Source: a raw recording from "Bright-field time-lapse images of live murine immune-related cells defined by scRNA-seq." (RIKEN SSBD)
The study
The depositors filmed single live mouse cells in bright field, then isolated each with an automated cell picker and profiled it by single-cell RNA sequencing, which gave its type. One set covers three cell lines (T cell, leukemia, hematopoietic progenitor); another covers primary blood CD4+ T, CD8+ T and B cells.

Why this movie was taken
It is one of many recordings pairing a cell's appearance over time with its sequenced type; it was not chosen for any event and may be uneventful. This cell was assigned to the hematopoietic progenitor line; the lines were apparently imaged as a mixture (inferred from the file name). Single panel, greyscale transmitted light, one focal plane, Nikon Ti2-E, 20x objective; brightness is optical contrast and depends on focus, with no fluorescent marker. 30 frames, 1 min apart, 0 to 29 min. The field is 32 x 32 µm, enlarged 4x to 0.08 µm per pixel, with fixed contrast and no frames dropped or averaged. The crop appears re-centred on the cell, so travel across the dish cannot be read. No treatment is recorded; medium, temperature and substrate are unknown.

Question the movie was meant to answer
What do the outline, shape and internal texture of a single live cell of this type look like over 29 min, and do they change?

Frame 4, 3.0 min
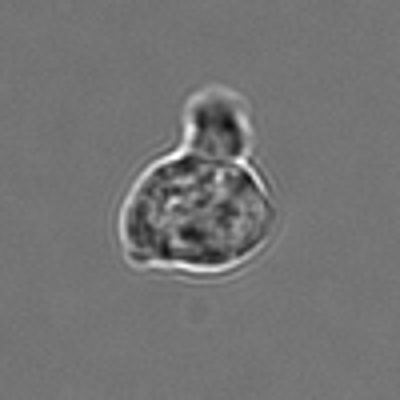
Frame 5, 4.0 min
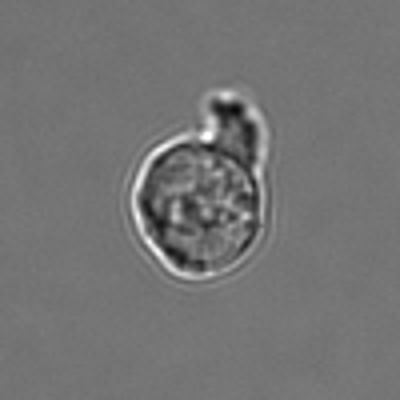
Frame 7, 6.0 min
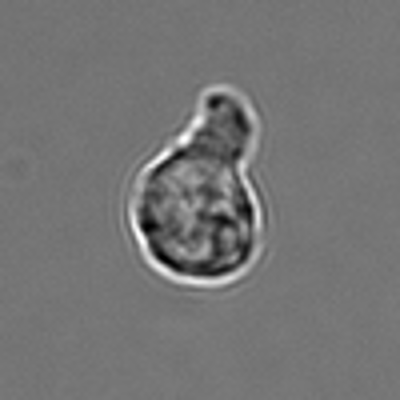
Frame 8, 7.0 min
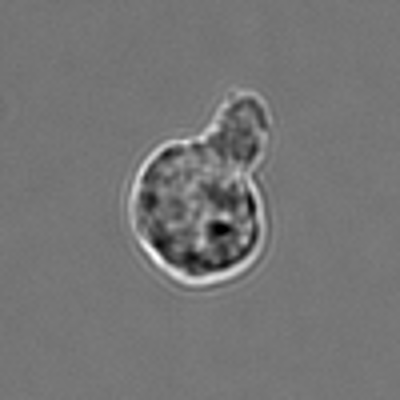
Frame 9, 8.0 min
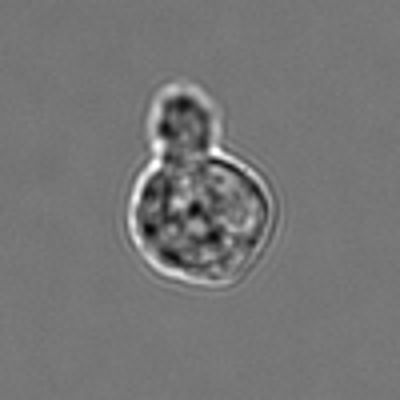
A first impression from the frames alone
Faint background features repeatedly pass the cell in one direction, so relative travel may be partly recoverable from the re-centred crop. Seen: a faint ring below and to one side of the cell at 2 min is nearer at 3 min. A similar ring lies on the far side at 5 min and near the crop edge at 6 min, as if one feature passed behind the cell. A similar passage fits 10 to 13-14 min, and the dark discs at 20-21 min shift the same way, further. By-eye displacement is roughly 5-8 um/min, and more for the discs. Inference: either the cell moves steadily in the opposite direction past fixed dust or blemishes, or particles stream past it in a current. If the cell moves, the lobe mostly points sideways or backward but points roughly forward at 20 min, which argues against simple migration with a trailing uropod and fits passive drift better. The notes treated travel as unreadable. The features are very faint and their identity across frames is assumed.

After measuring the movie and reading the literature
Cell's hidden travel recovered from background grain
Although the movie is re-centred on the cell, faint fixed speckle in the background shows that this one blood progenitor cell shifted almost straight for about 240 micrometres across the image frame in 28 minutes; whether it crawled, drifted in the liquid or was carried with the dish is untested.

The test that would decide why this cell moves, comparison with neighbours on the same plate, could not be run: none enters this crop and the full field is unavailable. What can be tested is whether a movie re-centred on one progenitor cell still holds evidence of its travel. It does.

The faint rings and discs are real and shift left and up in the crop, and the grain between them shifts too. Correlating that grain with the cell masked gives a displacement for each minute; 29 of 29 steps agree with at least one direct two- or three-minute comparison, against 0 of 29 for rotated frames. Discs moved with the grain to within 1 px in 4 of 7 passages; the automatic comparison failed in the other three, two of which agree by eye, and in the third one of two discs does not reappear where expected. The brightness slope within each frame, followed along the recovered path, predicts the total background change within half a grey level in 6 of 6 movies, and other movies' paths do not. Its step-by-step correlation in this movie is weak (p 0.19).

So particles do not stream past a still cell. Re-centring causes the apparent motion of the background, but by following a displacement of 243 um net in 28 min, 8.9 um/min, straightness 0.97, right and downward. The lobe swings from behind to ahead without steering the path, and speed does not follow lobe angle.

The cause is untested. A progenitor on plate 4 travels equally straight in a similar direction (33 against 27 degrees), but this match was noticed afterwards. A third progenitor, on plate 2, starts toward the same quadrant and then reverses; one leukemia cell heads elsewhere and less directly; a leukemia cell and a T cell hardly move. Straightness and a lobe that does not steer favour passive drift of a weakly attached cell. The bending heading, uneven speed and the trailing lobe on plate 4 fit crawling. Stage drift is not excluded here, as grain and shading may belong to the camera; on plate 4 one neighbour stayed within about 2 um of the fixed frame while the target moved about 10 um, in one step.

The record says travel cannot be read, and no source paper was found. Background-based alignment is known (PMC11355451), and medium shear is a recognised problem for weakly adherent leukocytes (PMC9763939). What remains is practical: grain gave a path for at least 24 of 29 steps in each of the six movies examined, and these paths should not be called migration until neighbours are compared. The observation stands; passive drift is about 0.5 likely and not shown.

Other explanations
1) Active persistent crawling, about 0.33. For: constant lobe activity, speed bursts, trailing lobe in plate4_45, leukemia plate8_3 with a trailing extension. Against: 0.97 straightness without a known gradient; lobe leads at about 15-21 min while travel continues.
2) Stage or plate drift relative to the camera, about 0.15. Grain and shading are probably camera/illumination-fixed, so they cannot exclude it here. Against, from other plates only: still cells on plates 8 and 11; in plate4_45 at 25-26 min one neighbour moved (-12,-24) px at best-fit radius vs grain (-17,-28), i.e. about 0-2 um in the fixed frame while the target moved about 10 um. One step, neighbour cut by the crop edge, fit depends on radius.
3) Particles streaming past a still cell, <0.02: grain, shading and discs share one displacement. The vanished disc may be one loose particle.
4) Tracking, cropping or codec artefact, <0.02: re-centring creates the apparent background motion but only by following a displacement; null 0/29, own-path shading agrees 6/6. A narrow mask did bias plate4_45 to false zeros through the cell's halo.

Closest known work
Nearest, PMC11355451 (opened, passages): aligns time-lapse frames from background features to correct stage drift. Same: static background gives frame displacement. Left as new: applying it backwards to recover a cell's path from a re-centred crop in this dataset, which is a practical step, not new biology.
PMC9763939 (opened, passages): confines weakly adherent B-leukemia lines under agarose because medium shear creates artefacts in direct tracking. Same concern; no such path measured.
PMC4649139 (opened, passages): stem/progenitor speed and straightness in marrow; intravital, not a dish.
PMC2794375 (opened, passages): uropod polarity in T cells, monocytes and progenitors under chemokine.
PMC11520405 (abstract only): immune-cell velocities >10 um/min, so our speed alone is ordinary.

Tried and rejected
Particle stream past a still cell (rejected). Speed-lobe coupling (none, p 0.65). Matching background patterns between movies to prove a camera-fixed pattern: 0 of 5 clearly above the flip null, though a single-frame positive control matched at z 13; inconclusive because fields need not overlap and those mosaics used narrow-mask tracking. Single-disc centroids were unreliable near the halo, replaced by patch correlation, which itself failed in 3 of 7 passages. Narrow-mask tracking of plate4_45 gave false zeros, corrected in checks. Identity of the discs (optics or dish debris) undetermined.

